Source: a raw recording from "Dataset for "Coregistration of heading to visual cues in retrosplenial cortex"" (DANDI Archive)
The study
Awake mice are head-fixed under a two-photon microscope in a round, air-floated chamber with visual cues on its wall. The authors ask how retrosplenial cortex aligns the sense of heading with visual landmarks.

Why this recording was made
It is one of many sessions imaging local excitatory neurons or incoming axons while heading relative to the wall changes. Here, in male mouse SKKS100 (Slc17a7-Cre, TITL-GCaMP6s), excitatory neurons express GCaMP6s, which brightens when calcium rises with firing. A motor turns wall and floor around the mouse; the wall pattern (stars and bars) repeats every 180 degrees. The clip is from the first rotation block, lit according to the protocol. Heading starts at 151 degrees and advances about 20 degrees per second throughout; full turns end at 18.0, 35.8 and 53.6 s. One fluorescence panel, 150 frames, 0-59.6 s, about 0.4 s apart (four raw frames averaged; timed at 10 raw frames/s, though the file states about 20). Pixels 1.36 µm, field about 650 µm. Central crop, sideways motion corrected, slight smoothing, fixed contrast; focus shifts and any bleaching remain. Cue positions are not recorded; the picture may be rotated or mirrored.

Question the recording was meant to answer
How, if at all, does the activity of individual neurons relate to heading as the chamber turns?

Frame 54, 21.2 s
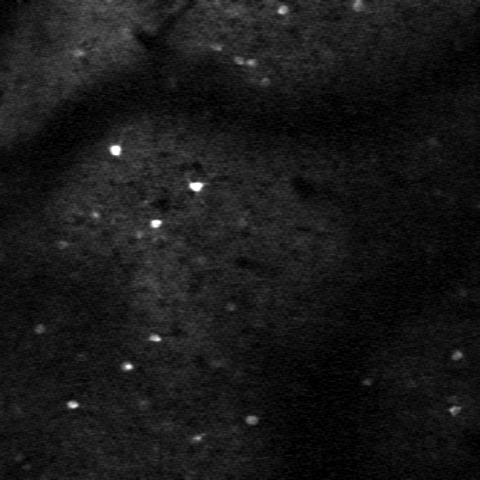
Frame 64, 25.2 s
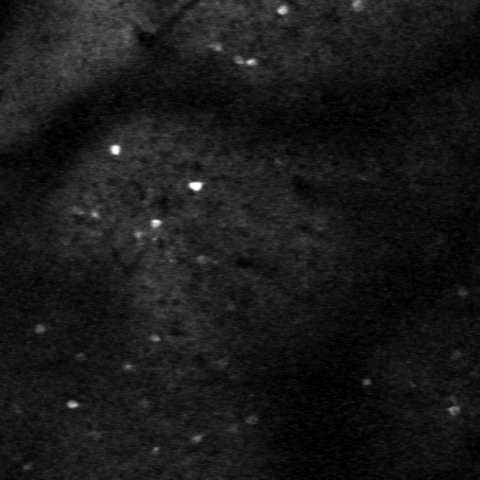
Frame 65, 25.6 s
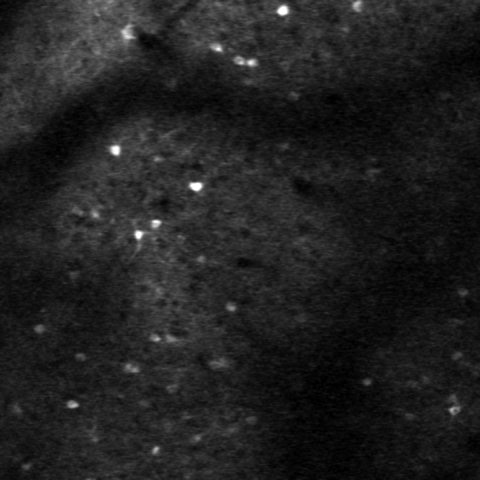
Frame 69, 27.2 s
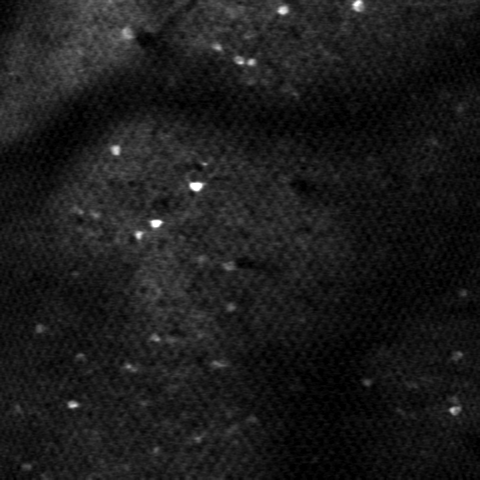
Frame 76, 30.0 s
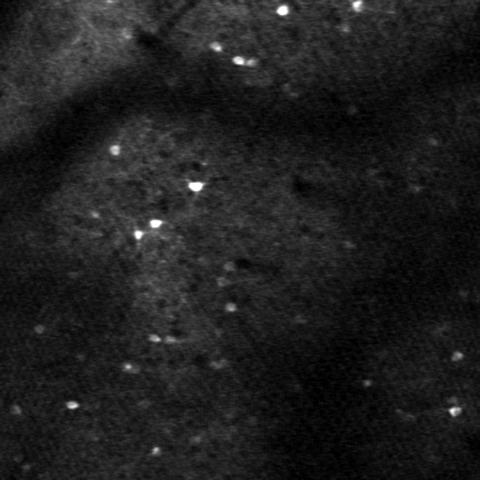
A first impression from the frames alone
An edge neuron brightens at about half-turn spacing across several successive half turns. This soma looks brightest around 18.4, 27.2-28.8, 35.6 and 44-45.6 s, about 9 s apart, near 159, 336-8, 147 and 320-349 degrees. A response to a wall that repeats every 180 degrees would look like this. It is also visible at 1.6 s and moderately at 52.4 s. Against it, no clear response is seen near 9-10 s, and it is bright again off schedule at 57.6 s. The notes do not follow this cell. It was picked from many cells, and the population half-turn correlation was only slightly above shuffle.

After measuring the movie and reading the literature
Four flares in a row, no proven half-turn rhythm
A nerve cell at the edge of the picture flares strongly in four half turns in a row at roughly the right spacing, but it misses or mistimes others and 22 to 38 of 181 cells score better, so this one-minute clip does not show that it follows the repeating wall pattern, nor rule it out.

First, what is missing: held-out rotation blocks and darkness, the tests that would decide, are not in this clip. A one-minute excerpt with fewer than seven half turns can neither establish nor exclude half-turn tuning in one erratic cell.

The mouse stays still while a wall that looks the same every half turn goes round it, so a cell driven by the wall should flare about every 8.9 s at the same phase.

Seen: the cell is real, at the top edge, partly cut by the crop, with large slow calcium rises. Its position is stable and its top and bottom brighten together (0.96), so edge displacement is rejected. Its four largest onsets, 18.4, 26.0, 34.4 and 43.6 s, all fall within 37 degrees modulo 180; a smaller one at 0.8 s also fits, making five of seven half turns. But nothing clear happens near 9 s, little near 53 s, and off-phase bursts occur near 30, 48 and 56-58 s. Phase clustering falls from 0.88 with four onsets (uncorrected p 0.019) to 0.20 with twelve (p 0.46).

Tested: across half turns, reliability is 0.087 (p 0.21) and the cell ranks 39th of 181 for half-turn power. In the reader's favourable stretch it ranks 29th; choosing each cell's best four half turns, 23rd; by raw half-turn correlation (0.40), 25th. It scores higher at 170 than at 180 degrees. Runs of four aligned onsets appear in 33 of 181 cells at 180 degrees and in 35, 27 and 33 at 160, 170 and 190. Such a run is common among slow, irregular traces.

Limits: the reliability test finds 53-81% of synthetic half-turn cells, but only 25-44% if they miss two half turns. The negative is therefore weak for an erratic cell, and I keep 25% for that rival. In the main movie 11.6% of cells pass p<0.05 at 180 degrees; at matched cycle number 7.7% pass, fewer than at 160 or 190, so the excess is not specific to the wall's period.

Other movies: one shares the field but not the cell, one is another field, three were not analysed. Neither same-mouse movie has a clear 180-degree peak, and one may not have a symmetric wall.

Untested: cause. Local coupling (0.53) suggests shared or state-related activity, but no behaviour data exist and out-of-focus light may contribute.

The source paper already reports retrosplenial cells with two peaks 180 degrees apart, and rat studies report related cells. My verdict of 'not real' means that no rhythm beyond chance was shown; the flares themselves are real. Nothing new remains beyond one unproven example.

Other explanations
1) Erratic landmark or alignment cell driven by the repeated wall: about 25%. For: 4 of 4 largest onsets within 37 degrees, 5 of 7 half turns including 0.8 s; raw half-turn correlation 0.40; published class; test underpowered if two half turns are missed. Against: chance-level reliability, off-phase bursts, 22-38 of 181 cells score higher.
2) Purely state- or movement-locked activity without heading content: about 7% as sole cause. For: neuropil correlation 0.53. Against: global-image correlation 0.27; global signal at the four onsets z = -0.5, 2.4, 0.7, -0.9. Untested: no behaviour data.
3) Unimodal heading cell: about 3%. Against: 360-degree R2 0.012.
4) Motion, focus, crop or display artefact as main cause: about 5%. Against: stable centroid, 0.96 top/bottom correlation. For: clipped soma, saturation, uncorrected axial shifts.

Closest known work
PMC10082791 (opened in passages; nearest, and the source): same preparation and symmetric wall, RSC somata with two peaks 180 degrees apart, shown with many trials, reliability tests and dark blocks; this clip has under seven half turns and no dark block. Nothing is left as new beyond one unproven example. PMC11399390 (opened in passages): rat RSC and postrhinal head direction cells become bidirectional when a cue is duplicated on the opposite wall; freely moving, tetrodes. PMC9761682 (opened in passages): rat RSC tuning mirrors environment symmetry; multicompartment boxes, persists in dark. PMC6055052 (opened in passages): model of RSC bidirectional cells, summarising Jacob et al. 2017. PMC7064342 (abstract opening only): RSC neurons anchored to landmarks in a head-fixed task; not a rotating symmetric chamber.

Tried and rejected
Edge displacement, sideways motion and neuropil factor as causes. Repeated frames: none (smallest frame difference 5.1). Following the cell in rec_16005706: no matching soma. Processing: averaging four raw frames blurs timing to 0.4 s (about 8 degrees) and smoothing, crop, gamma and saturation can distort peak height, but none would create 9-s spacing; the short excerpt (600 of 7550 raw frames) can, by leaving few cycles.
Population, including results against my reading: mean half-turn correlation -0.022, -0.067, 0.016 in main, 706, 708. Cells with p<0.05 at 180 degrees, six half turns: 11.6, 6.9, 8.2%, above the nominal 5%. With five cycles: 7.7, 5.2, 6.7%. Main has 11.6% at 160 and 10.5% at 190; 706 has 10.3% at 190; 708 is highest at 170 and 180 (both 6.7%). The main-movie excess is thus not specific to 180; weak true tuning in some cells is not excluded, and (79,212), 0.65, and (140,220), 0.53, look better than the target but were not validated. Cells with runs of four in 706: 16 at 180 against 12 and 11 at 170 and 190; in 708: 19 against 21 and 19. One script failed, redone in a check.

